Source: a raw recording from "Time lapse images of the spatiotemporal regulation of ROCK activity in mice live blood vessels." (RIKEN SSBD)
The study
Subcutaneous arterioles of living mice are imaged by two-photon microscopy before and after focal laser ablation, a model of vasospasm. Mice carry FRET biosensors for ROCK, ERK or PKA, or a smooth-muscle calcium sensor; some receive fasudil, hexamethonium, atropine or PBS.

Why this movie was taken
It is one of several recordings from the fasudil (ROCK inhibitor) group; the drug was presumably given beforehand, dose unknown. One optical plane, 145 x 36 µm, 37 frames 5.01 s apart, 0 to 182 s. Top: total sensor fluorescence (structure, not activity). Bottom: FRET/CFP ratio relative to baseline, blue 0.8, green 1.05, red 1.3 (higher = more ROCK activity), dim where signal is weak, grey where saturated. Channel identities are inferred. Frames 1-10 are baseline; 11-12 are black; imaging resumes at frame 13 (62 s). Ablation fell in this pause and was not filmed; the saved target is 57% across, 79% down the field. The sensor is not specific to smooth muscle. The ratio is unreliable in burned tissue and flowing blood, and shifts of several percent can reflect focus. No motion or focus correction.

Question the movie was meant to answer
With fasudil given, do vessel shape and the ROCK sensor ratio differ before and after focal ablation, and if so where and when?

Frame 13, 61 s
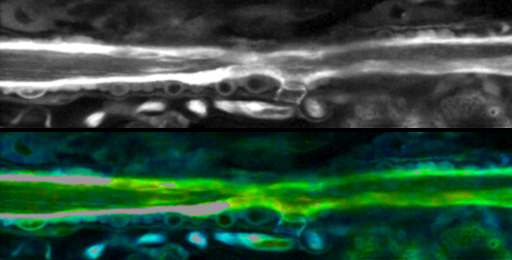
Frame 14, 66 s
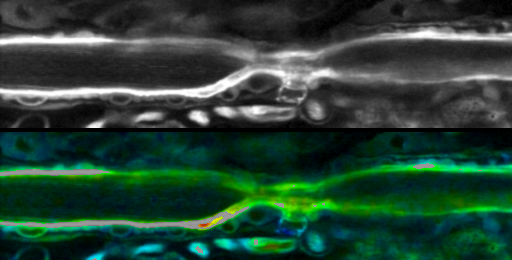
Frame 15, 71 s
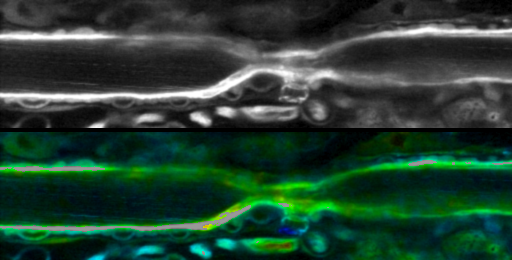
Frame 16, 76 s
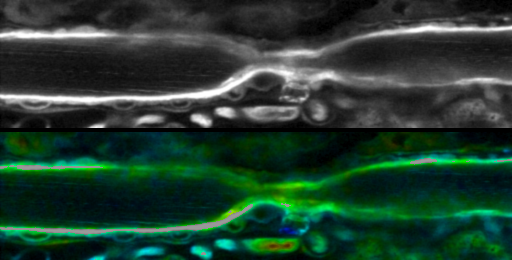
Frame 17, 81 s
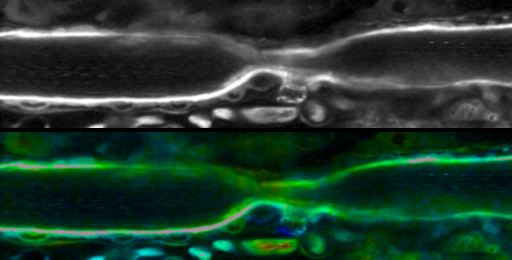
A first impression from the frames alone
The lasting pinch is centred on a neighbouring cell, not on the ablated spot. The burned pocket lies at the saved target, but the arch that narrows the lumen most peaks roughly 7-8 µm away (by eye), over the large dark-centred cell beside the pocket. The wall past the pocket on the other side makes no comparable arch. By the end almost all the remaining indentation is this arch. A surviving smooth muscle cell next to the lesion, flooded with calcium, could generate or hold the spasm while the hit cell cannot contract. Alternatively, the cut inner lining is under lengthwise tension and its free edge has recoiled and buckled inward. The notes treat the injured segment as one unit; the offset separates active neighbour contraction from passive damage.

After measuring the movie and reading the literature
The pinch peaks beside the burn
After a laser burn to a small artery, the burned spot itself stays back while the wall beside it bulges inward 6-9 micrometres away, in three of the three recordings that could be traced; whether one neighbouring muscle cell causes this was not tested.

After the laser burn this arteriole narrows sharply, then reopens over two minutes. The reader saw that the injured wall bulges inward most not at the burned pocket but beside it. That is correct: the peak stays at 261-265 pixels in 9 of 9 reported frames against a target at 292, about 8.8 um away, or 7.4 um from the pocket late in the film.

Three parts need narrowing. The bulge is relaxing throughout, from 8.8 to 4.3 um. The wall beyond the pocket bulges nearly as much at first (6.9 um) and less later (1.7 um). And the opposite wall lines up with the arch in only 7 of 19 frames; in the other 12 its peak is within 2 um of the target.

The neighbour-cell cause is untested: calcium was not imaged and there is no depth stack. The one test possible did not support it. Cell thickness and arch height fall together (r = 0.95), but with the shared decay removed the correlation is 0.10, near the measuring limit. In its favour, the cell, probably circular smooth muscle seen in cross-section (inferred), is still 5.1 um thick at frame 18 when the next cell is 3.5 um, and the arch keeps half its frame-19 height while the far shoulder keeps a third. Against it, the sensor falls equally in arch and far shoulder.

Other movies changed my view. Two of the five opened could be traced on both walls, and in both the burned wall peaks beside the target: 6-9 um in 8b (19 of 19 frames) and 6-12 um in 10d (17 of 17), on the other image side from the main movie. In 8b the bulge is small; in 10d debris sticks to it. Their uncut walls peak within 4 um of target in 19 of 19 and 12 of 17 frames. Of the rest, 13d and the control were obstructed and hexamethonium_4c had no lasting pinch.

So the simplest reading, still inferred, is a focal band of constriction around the burn in which the burned patch does not move in, leaving a notch with unequal shoulders. Why one shoulder dominates and lasts is unexplained. Buckling of torn lining is less likely but open: a gap of about 5 um persists under the arch, although 10d shows a similar arch on an uncut wall.

No projection or averaging made the offset, but a single plane could misplace the true centre. The claim covers three fasudil-group movies and not other groups. The source paper was not found. The nearest paper opened, PMC9481242, shows tightly focal constrictions around a light spot, without injury or offset.

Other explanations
1. One surviving neighbour drives and holds the spasm (about 20%). FOR: arch cell 5.1 um thick at frame 18 when the next cell is 3.5; the arch relaxes more slowly than the other bulges; uncut wall aligned with the arch in 7 of 19 frames. AGAINST: no coupling beyond the shared decay (detrended r = 0.10, changes r = -0.05); a bent wall can reshape a cell passively; late, the cell is 3.6 um against about 3 um while 4.3 um of arch remains; sensor ratio equals that of the far shoulder (unreliable near burns and under fasudil). Calcium untested.

2. Torn lining recoils and buckles (about 15%). FOR: frayed, steep edge by the pocket; arch over an empty gap; cell largely thinned; one-sided shoulders in 3 of 3 would also fit. AGAINST: the uncut wall moves in too, 5.4 um at frame 14; smooth subsidence; 10d has an arch with a gap on the uncut wall.

3. Plane, focus or drift artefact (about 5%). A single plane could miss the pocket's or pinch's true centre and this cannot be excluded. AGAINST: arch stays within 4 px, far walls return to within about 1 um of baseline, and two tracing methods agree. No projection or time-averaging was used.

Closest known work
Nearest: PMC9481242 (passages opened), two-photon optogenetic stimulation of brain arteriole mural cells. Same: focal stimulus, constriction confined to a few tens of um, minimal spread along the vessel. Different: no injury, no burned patch, no offset. Left as new: only the um-scale offset of the burned wall's peak from the target, 3 of 3 traceable movies. PMC11406265 (passages opened): laser injury of brain capillaries, hyperacute and later upstream constriction. Same: injury-evoked constriction away from the hit point. Different: remote segment, capillary injury, days to weeks. PMC7383902 (opened by keyword): review of intravital FRET imaging; no vasospasm passage returned. PMC4188025 (abstract only): smooth muscle calcium in ear arterioles; no ablation.

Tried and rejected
First gradient tracing jumped to outer structures. Watershed cell areas leaked. Threshold tracing failed in 10d outside frames 33 and 36 and in main frame 19; 8b's burned wall looked nearly symmetric there. Banded ridge tracing replaced it and reversed my first view that the offset did not repeat. Late 8b burned-wall trace has a dip of 2 um near 355 px, probably a jump. Hexamethonium_4c centroids are meaningless, no local peak. Cell 226 thickness at frames 16-17 (6.4 um) is a detection error. Ratio comes from display colours with saturated and dim pixels dropped.

